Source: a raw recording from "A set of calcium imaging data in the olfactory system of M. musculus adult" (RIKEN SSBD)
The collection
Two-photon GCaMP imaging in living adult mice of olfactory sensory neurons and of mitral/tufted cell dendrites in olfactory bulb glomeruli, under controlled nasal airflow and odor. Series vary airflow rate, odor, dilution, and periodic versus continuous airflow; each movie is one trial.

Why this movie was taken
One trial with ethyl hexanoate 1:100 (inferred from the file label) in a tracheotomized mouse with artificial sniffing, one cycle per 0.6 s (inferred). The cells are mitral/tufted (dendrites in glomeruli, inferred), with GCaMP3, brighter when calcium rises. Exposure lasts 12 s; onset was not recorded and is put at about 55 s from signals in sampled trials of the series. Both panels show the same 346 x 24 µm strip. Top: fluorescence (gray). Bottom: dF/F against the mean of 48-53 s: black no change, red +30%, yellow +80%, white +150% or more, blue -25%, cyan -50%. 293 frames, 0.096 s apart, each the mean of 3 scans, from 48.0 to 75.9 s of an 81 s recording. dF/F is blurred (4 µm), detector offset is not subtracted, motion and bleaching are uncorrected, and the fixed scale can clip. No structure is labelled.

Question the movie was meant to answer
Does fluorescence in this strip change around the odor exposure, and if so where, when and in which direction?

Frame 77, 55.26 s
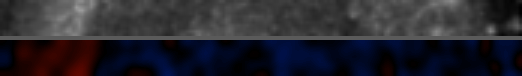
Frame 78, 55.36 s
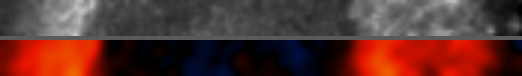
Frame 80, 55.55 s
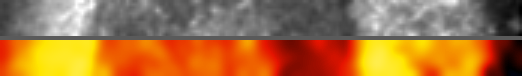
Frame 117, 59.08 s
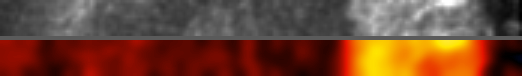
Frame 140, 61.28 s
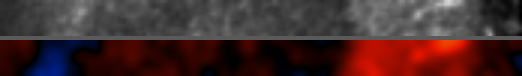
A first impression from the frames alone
The earliest and strongest responder reverses to below-baseline calcium while its neighbour keeps firing. Seen: the band leads the onset, holds about 110-125%, falls below baseline near 59.8 s and reaches 15-20% down, beneath its clean-air troughs. The second territory bursts with every sniff throughout. The suppression eases within about 0.5 s of the missed odor crest near 67.5 s. Inference: besides adaptation or interneuron inhibition, a sensitive glomerulus whose sensory neurons are driven into depolarization block would respond first and strongly, fall silent during odor, and recover as concentration falls. The rapid easing fits something maintained by the odor rather than a slow depletion. The notes say two other trials repeat the reversal.

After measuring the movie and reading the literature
Strong odor responder drops below rest, neighbor continues
In three of three trials on one patch of a mouse's olfactory bulb, one region answered an odor strongly, then within about 3-5 seconds fell below its clean-air calcium level and largely stopped following the sniffs, while a region about 230 micrometers away answered all 20 sniffs; the cause is untested.

What could not be tested comes first. There is no sensory-neuron, glutamate, dilution, odorless or drug comparison, so mechanism is inference. The evidence is one region in three trials of one strip. Two parts of the original claim came out against it. The band does not lead: it and the neighbor cross +20% in the same frame in 3 of 3 trials. And the suppression eases rapidly in only 1 of 3; in the other two about 62% of the deficit remains 4-5 s after the last odor crest.

The reversal itself stands in 3 of 3. The bright band rises by 90-120% at least, crosses its baseline 3-5 s after onset and averages -13%, -26% and -25% late in the odor. In trial 20 this is only just under its clean-air troughs. The territory beside the dark margin gives exactly 20 bursts per trial. Of five named regions only the band is sustained below baseline.

Sniff-following is also lost, but not wholly. Its amplitude falls from 47 to 11, 65 to 7 and 63 to 4 units, and the remainder, above noise, is turned 151-173 degrees from its clean-air phase. I had first called this silence; that was too strong. The nearly equal low level reached from unequal baselines suggests a floor but depends on equal display scaling.

Could processing have made it? The strip is an excerpt of one plane, three scans are averaged, and the color panel is blurred by 4 µm. These limit onset timing and borders, and clipping limits peaks, but the drop appears in both panels. Simulated shifts larger than those measured change the band by at most 1.5%. Movement in depth is not fully excluded, because fine structure correlates less well between baseline and reversal.

Loss of sensory drive by fast adaptation is my first choice at about 45%, with depolarization block a possible step (12%). Adapting glutamate signals that M/T calcium follows (PMC8059884) and the long tail support it. Inhibition between glomeruli is close behind at 40%: the inverted residual, and the step up when the neighbor stops, favor it, as does work on sensitive glomeruli (PMC11908152). The long tail speaks against it. The two may combine.

A dilution series with axon calcium or glutamate in the same glomerulus would decide: axons still following clean-air sniffs just after odor would favor inhibition.

Nearest in print is PMC8059884, with adapting and biphasic responses over 3-4 s. What is left is the loss and near-inversion of sniff modulation within a 12 s exposure, not found in the passages opened. The source paper could not be read.

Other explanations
(1) Interglomerular or feedforward inhibition: about 40%, raised after a check. For: residual modulation opposite in phase to active neighbors in 3 of 3 trials; step up when B stops; sensitive M/T glomeruli are often non-monotonic and suppression grows with excitation elsewhere (PMC11908152); output adapts more than input (PMC8474650). Against: most of the deficit outlasts B's bursting by 3-4 s in 2 of 3 trials; suppressive M/T calcium was very rare in glomeruli with excitatory glutamate. The opposite phase could also be a delayed weak drive. Adaptation and inhibition may act together.
(2) Sensory-neuron depolarization block as the main cause: about 12%, counted within the best explanation. For: strong response before the fall; sodium-channel inactivation at high odor levels is proposed in mouse (PMC6045664). Against: the arguments offered for it, lead and rapid easing, fail (0 of 3 and 1 of 3), and the residual is phase-inverted. Slow recovery alone does not exclude it.
(3) M/T after-hyperpolarization or M/T block: about 10%. B's post-odor dip shows that after-effects occur here.
(4) Focus change, motion, bleaching or processing: about 5%. Against: reversible, sharp right border, 3 of 3 trials, lateral shifts too small. Axial movement is not fully excluded: fine-structure correlation in M1-M2 falls from 0.95-0.97 (within baseline) to 0.79-0.87 (baseline v reversal), though it is also only 0.82-0.87 baseline v late post-odor, and activity itself changes the pattern.

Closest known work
Nearest: PMC8059884 (opened). Same: adapting, suppressive and biphasic glomerular responses (biphasic in 3.5% of glutamate pairs), strong adaptation at higher concentration, M/T calcium following glutamate. Differs: 3-4 s odors. Left as possibly new, in passages opened: a 12 s exposure in which clean-air sniff modulation shrinks and inverts in phase during the reversal and takes seconds to return.
PMC11908152 (opened): non-monotonic M/T glomeruli explained by lateral inhibition; concerns concentration, states it is not rapid adaptation.
PMC8474650 (opened): output adapts more than input; polarity change across repeated pulses in 18 of 500 measurements, not within one exposure.
PMC4585128 (opened): peripheral habituation after 30 s odor; cites Lecoq 2009 (not opened) for fast peripheral adaptation.
PMC6045664 (opened): proposes sodium-channel inactivation in mouse ORNs; mechanism only.
PMC5890244 (opened): sister M/T cells respond uniformly to the strongest ligand.
PMC4219419, PMC6597857, PMC3578271: search openings only.

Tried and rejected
Onset lead: absent in 3 of 3. Rapid release as a general feature: 1 of 3. Lateral motion and bleaching: too small. Complete silence: withdrawn, because residual modulation exceeds noise in 3 of 3 (11.1 v 1.3, 7.4 v 1.4, 3.6 v 0.9). Bleed from neighbors as the source of that residual: unlikely, because its phase is opposite to theirs. Post-odor rise in trial 20 (+17%) as rebound: read as return from a low baseline, since 411 is near the other trials' baselines of 377-396. Shared floor as proof of silence: weakened, because absolute comparison assumes equal display scaling (post-odor M1 166, 161, 158 but B 191, 150, 163). Half-decay times in a check discarded: clean-air peaks crossed the onset threshold.

